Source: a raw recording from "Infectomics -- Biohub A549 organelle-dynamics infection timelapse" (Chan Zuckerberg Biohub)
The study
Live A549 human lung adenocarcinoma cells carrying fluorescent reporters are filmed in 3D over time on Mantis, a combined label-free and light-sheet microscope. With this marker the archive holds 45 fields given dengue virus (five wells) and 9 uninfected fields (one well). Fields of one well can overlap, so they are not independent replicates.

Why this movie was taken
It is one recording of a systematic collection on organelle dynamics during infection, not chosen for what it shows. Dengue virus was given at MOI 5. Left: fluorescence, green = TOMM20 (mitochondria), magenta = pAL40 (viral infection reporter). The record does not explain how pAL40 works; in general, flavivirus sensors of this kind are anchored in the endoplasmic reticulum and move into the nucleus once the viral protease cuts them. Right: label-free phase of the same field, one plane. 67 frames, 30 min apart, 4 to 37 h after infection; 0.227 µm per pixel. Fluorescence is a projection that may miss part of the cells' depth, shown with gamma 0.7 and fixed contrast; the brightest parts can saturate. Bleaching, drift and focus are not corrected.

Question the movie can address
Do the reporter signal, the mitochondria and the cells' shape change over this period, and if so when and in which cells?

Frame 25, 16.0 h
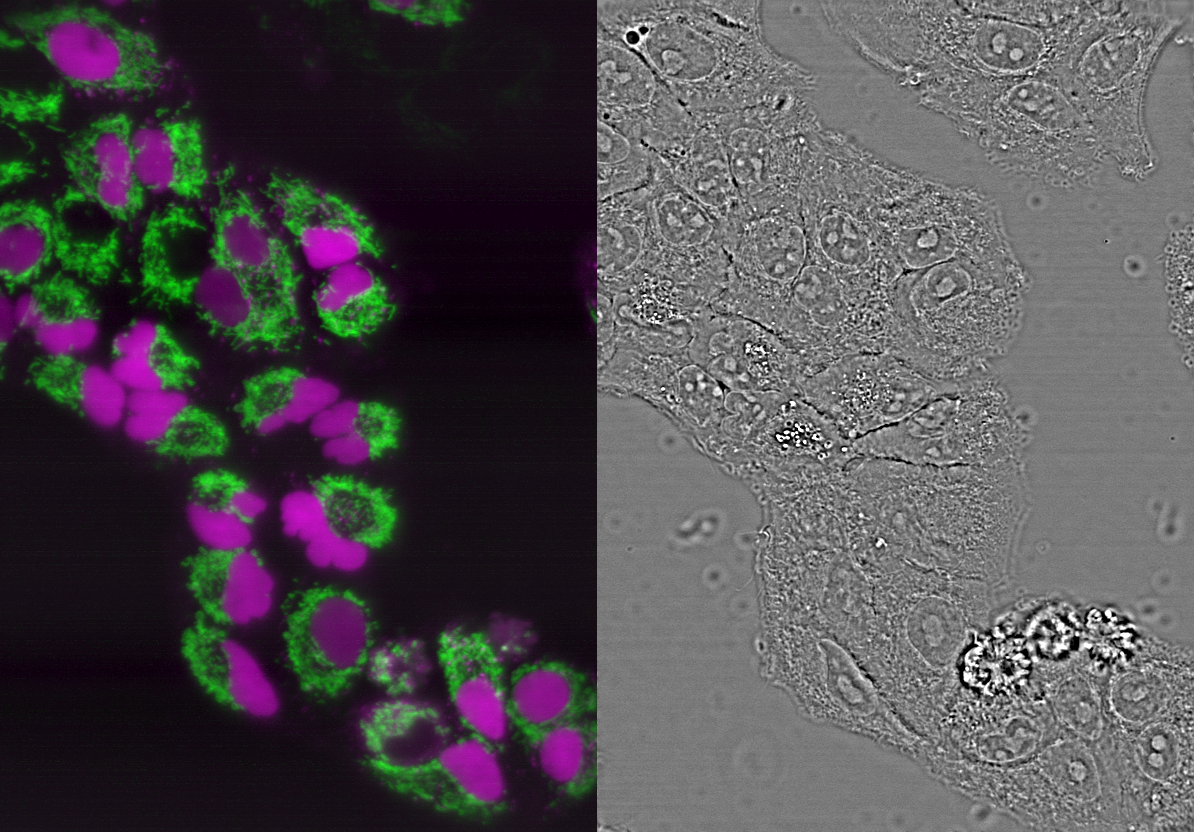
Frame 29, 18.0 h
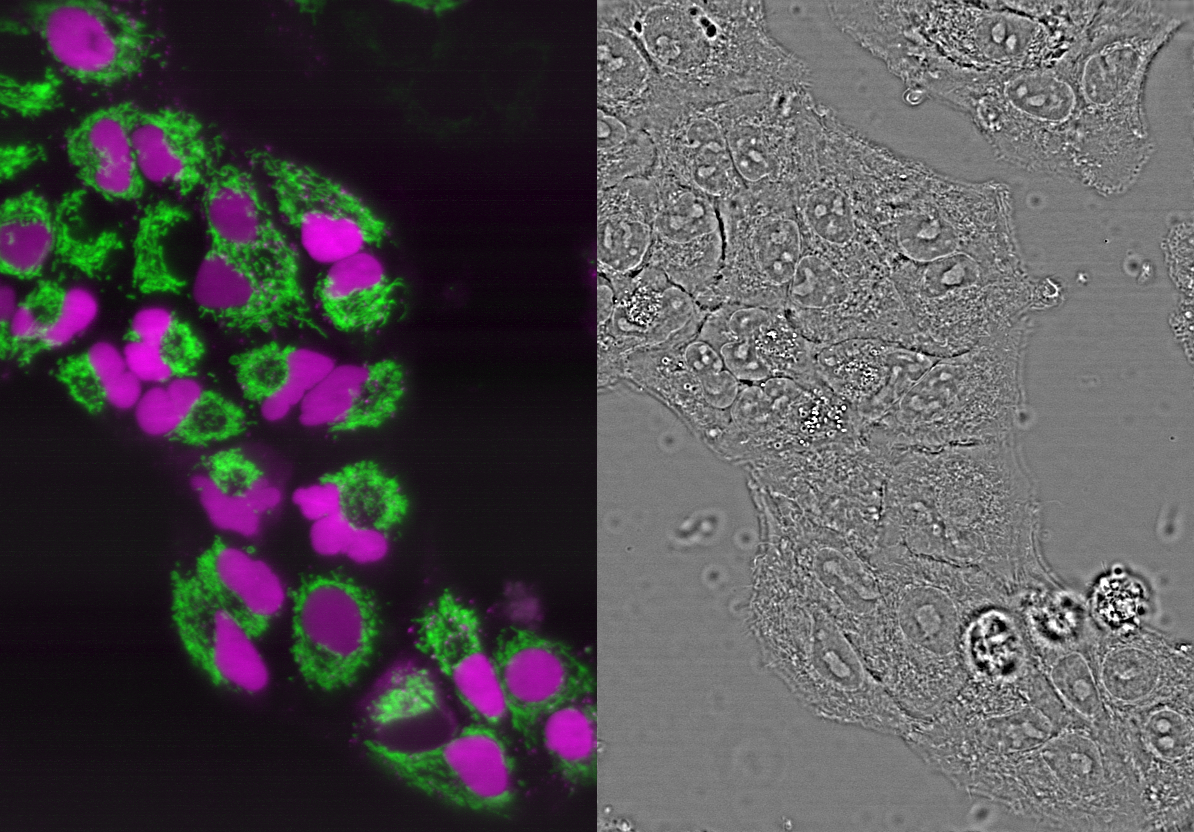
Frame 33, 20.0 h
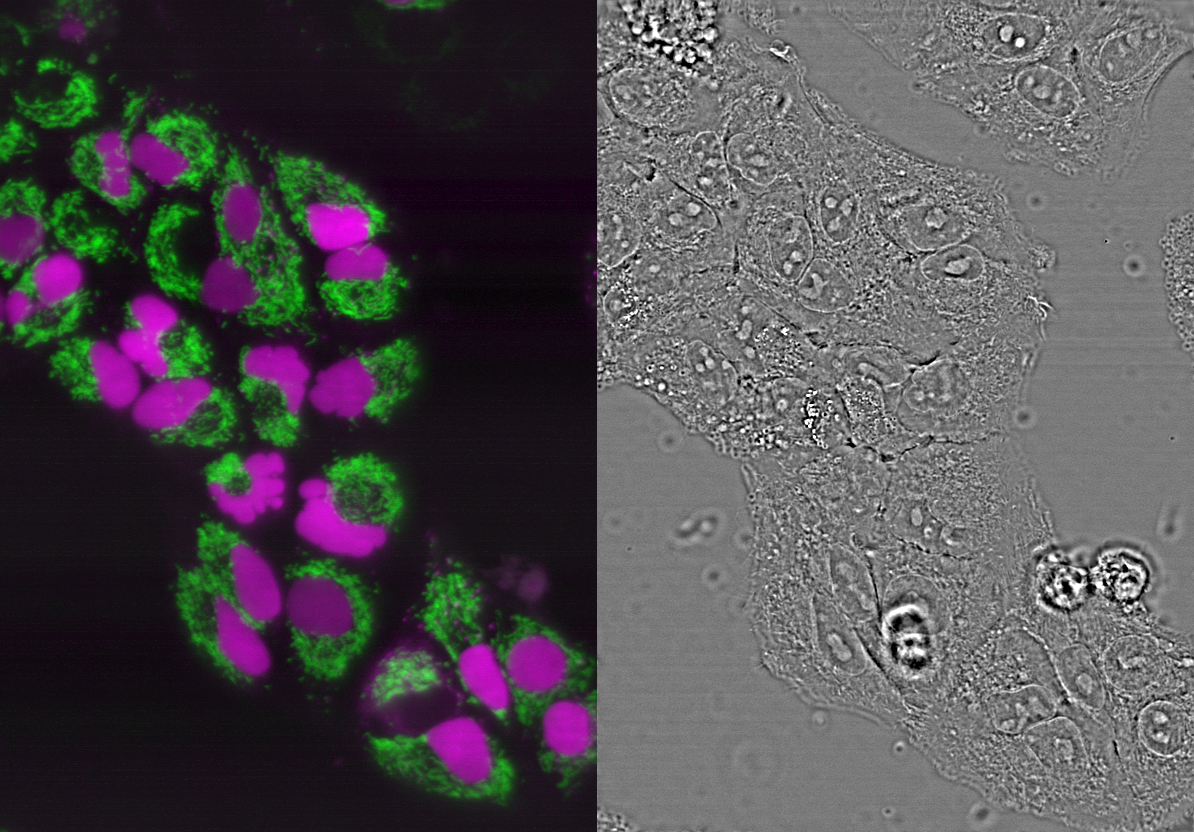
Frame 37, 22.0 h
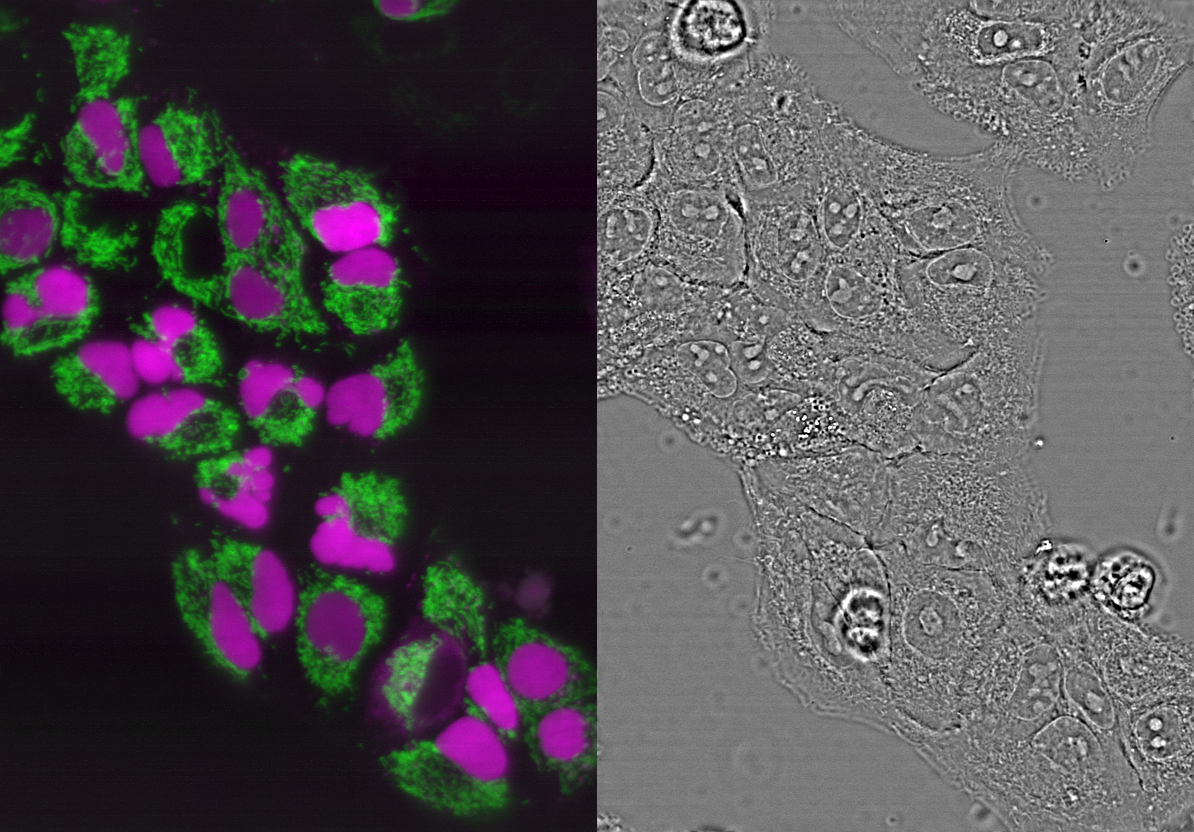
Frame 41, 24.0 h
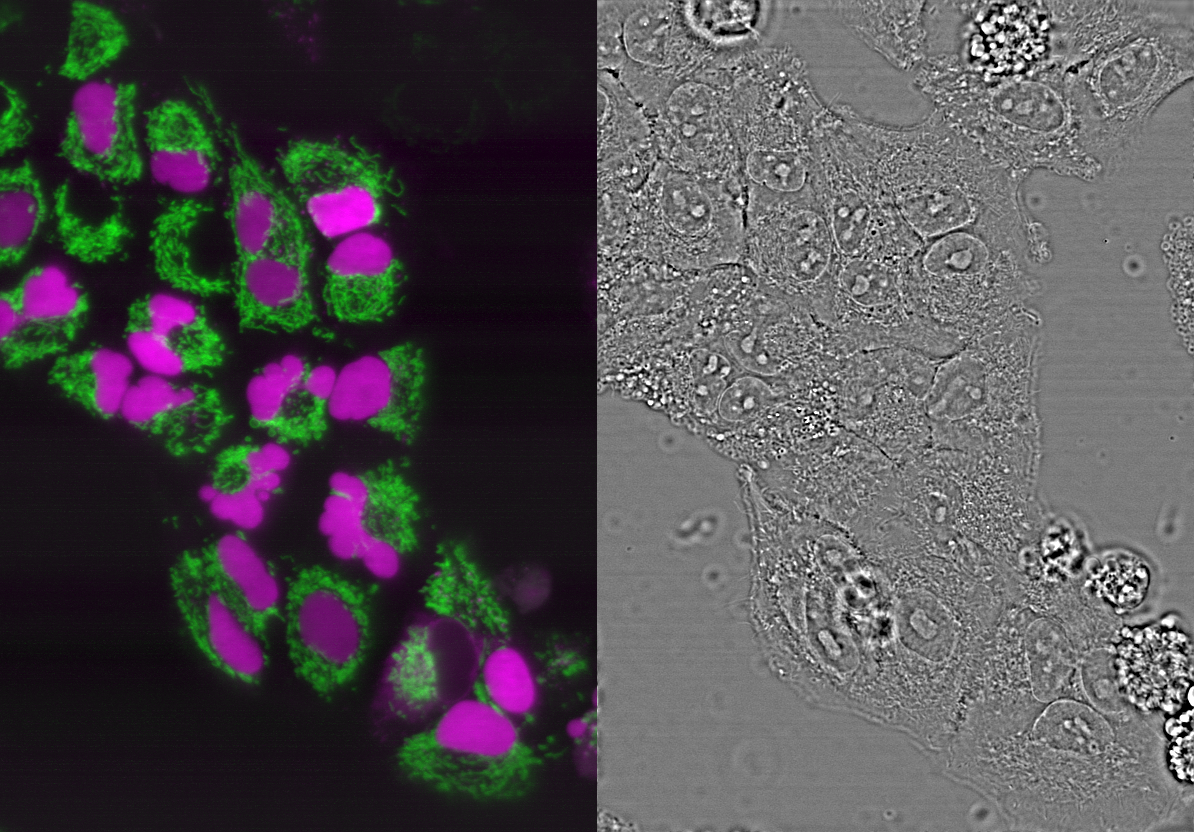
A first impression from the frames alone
One apoptotic body travels to a reporter-positive pair, stays there and shrinks: possible engulfment by epithelial cells. Seen: of the three condensed bodies in the lower cluster at 16-18 h, one moves steadily from about 18 to 21.5 h over roughly a fifth of the field width, while the other two stay together. It stops against the lower-left pair, loses its round refractile outline, becomes a smaller irregular dark-spotted inclusion by 24-26 h, and stays with those cells to 37 h. The notes do not follow it. Known: epithelial cells can engulf apoptotic neighbours, and surface capture with retrograde flow carries cargo toward the nucleus. Inference: infected cells still able to clear corpses could take up virus or antigen this way. The body could instead be rolling on top and shrinking by itself.

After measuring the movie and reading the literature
Dead cell drifts over neighbours and breaks up
One dead cell was carried about 30 micrometres across a sheet of living dengue-exposed lung cells in three hours and then broke into smaller pieces; the pictures do not show that any cell swallowed it, and a dead cell also broke up among living neighbours in an uninfected field.

Engulfment needs a z-position, an enclosing membrane or acidification, and none can be measured here: phase is one plane and fluorescence a projection that may miss the corpse. What follows concerns one corpse.

A cell in the lower cluster dies at 15.5-16.5 h and rounds into a body of about 200 µm² beside two others. Between 18 and 21 h this 1 of 3 travels 30.4 µm almost straight (directionality 0.85) while the other two and the background stay. Neither the projection nor drift can create this, as it is seen in single-plane phase against fixed debris.

It first crosses a third reporter-positive cell and then rests on the pair. In 14 of 14 overlaps the covered part of a nucleus is as bright as the rest of the same nucleus (0.93-1.05), and nuclei stay smooth. At rest, mitochondria are not thinned under it compared with the same place earlier and later; a test on real vacuoles found displacement in 4 of 4 frames. Three moving or arriving frames (29, 34, 35) do show less TOMM20 (about 0.82-0.90), which goes against this reading but does not last. A whole 15 µm body inside the cell at that depth is therefore unlikely. That it rides on top is inferred.

Between 23.0 and 23.5 h the outline is lost and pieces spread; defocus may contribute. One fragment overlaps the third cell's nucleus in all 9 frames from 27 to 31 h and is outside that cell at its division at 32.5 h. So the remains do not simply stay with the pair, and this fragment was probably not inside the third cell. Other pieces stay at the pair's edge to 37 h, mixed with the pair's own vacuole-like texture. TOMM20 is low beneath them at 36-37 h (19-22 against 32-36), at an edge with few mitochondria anyway; uptake of these pieces is open.

The whole sequence was recognised in 0 of 5 other movies. Its parts occur: in an uninfected field a burst cell's debris stays among live neighbours for 13 h (1 of 5), and an intact corpse drifts slowly in an infected field (1 of 5). The other uninfected field had almost no corpses. Infection is thus not needed for break-up; whether it changes transport is untested.

The nearest paper opened, PMC13522565, describes epithelial protrusions that push and disperse corpses without uptake; epithelial engulfment itself is also published (PMC5158079, PMC7448217). Best reading: passive carriage then disintegration (65%), with engulfment, mainly of small pieces, at 25%. Nothing here bears on virus or antigen uptake.

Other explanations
1. Engulfment by the pair (about 25%; mostly small pieces after 23 h, under 8% for the whole body). For: stops, loses outline, remnants persist 13 h, TOMM20 dips at arrival (21 h) and at 36-37 h. Against: intact nuclei, no sustained mitochondrial displacement, fragment leaves the pair's side of the boundary, no TOMM20-bright globules seen in the pair, whereas uninfected A2_002002 shows such globules to frame 67. That absence is weak: the corpse's own TOMM20 had faded from the projection by 17.5 h.
2. Retrograde actin flow as the carrier: untested; the body passes one cell's nucleus and continues, which centripetal flow on one cell does not predict.
3. Free rolling or convection: less likely, since neighbouring bodies stay and the route is straight; not excluded.
4. Stage drift: excluded (0-1 px). Defocus: cannot explain the travel, but may explain part of the fading and the apparent shrinkage from 23 h.
5. The late inclusion is the pair's own vacuolation: likely contributes after 28 h.

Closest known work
Nearest opened: PMC13522565 (passages): zebrafish epithelial arms push apoptotic targets and disperse them, separately from phagocytic cups. Same: corpses moved by epithelium without uptake. Differs: basal surface, embryo, actin imaging.
PMC5158079 (passages): monolayers extend protrusions over extruded apoptotic cells and engulf them. Differs: MDCK, bacteria, markers of uptake.
PMC7448217 (passages): airway epithelial cells engulf apoptotic cells. Differs: no virus or tracking.
PMC10837083 (passages): neighbours engulf enterocytes in Salmonella infection.
Abstracts only: PMC5299216 (beads moved by lamellipodial actin), PMC9640912 (dengue protease reporter).
Left as new: only a single example in a dengue-exposed A549 sheet, without proof of uptake.

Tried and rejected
Whole-frame registration followed cells, so static debris was used. Automatic tracks mix corpses, mitotic and vacuolated cells and linkage jumps: steps over 20 µm per 3.5 h occur in 7 of 22 and 4 of 14 uninfected tracks, so no rate comparison between conditions is possible. The automatic 30 µm figure for the B4 corpse is biased by the frame edge; replaced by an estimate by eye. The first TOMM20 test (under v ring) mixes different cells; replaced by same-nucleus and same-place tests. After frame 50 the segmentation jumps between debris and vacuoles. Searches on dengue or Zika and corpse uptake gave no match.

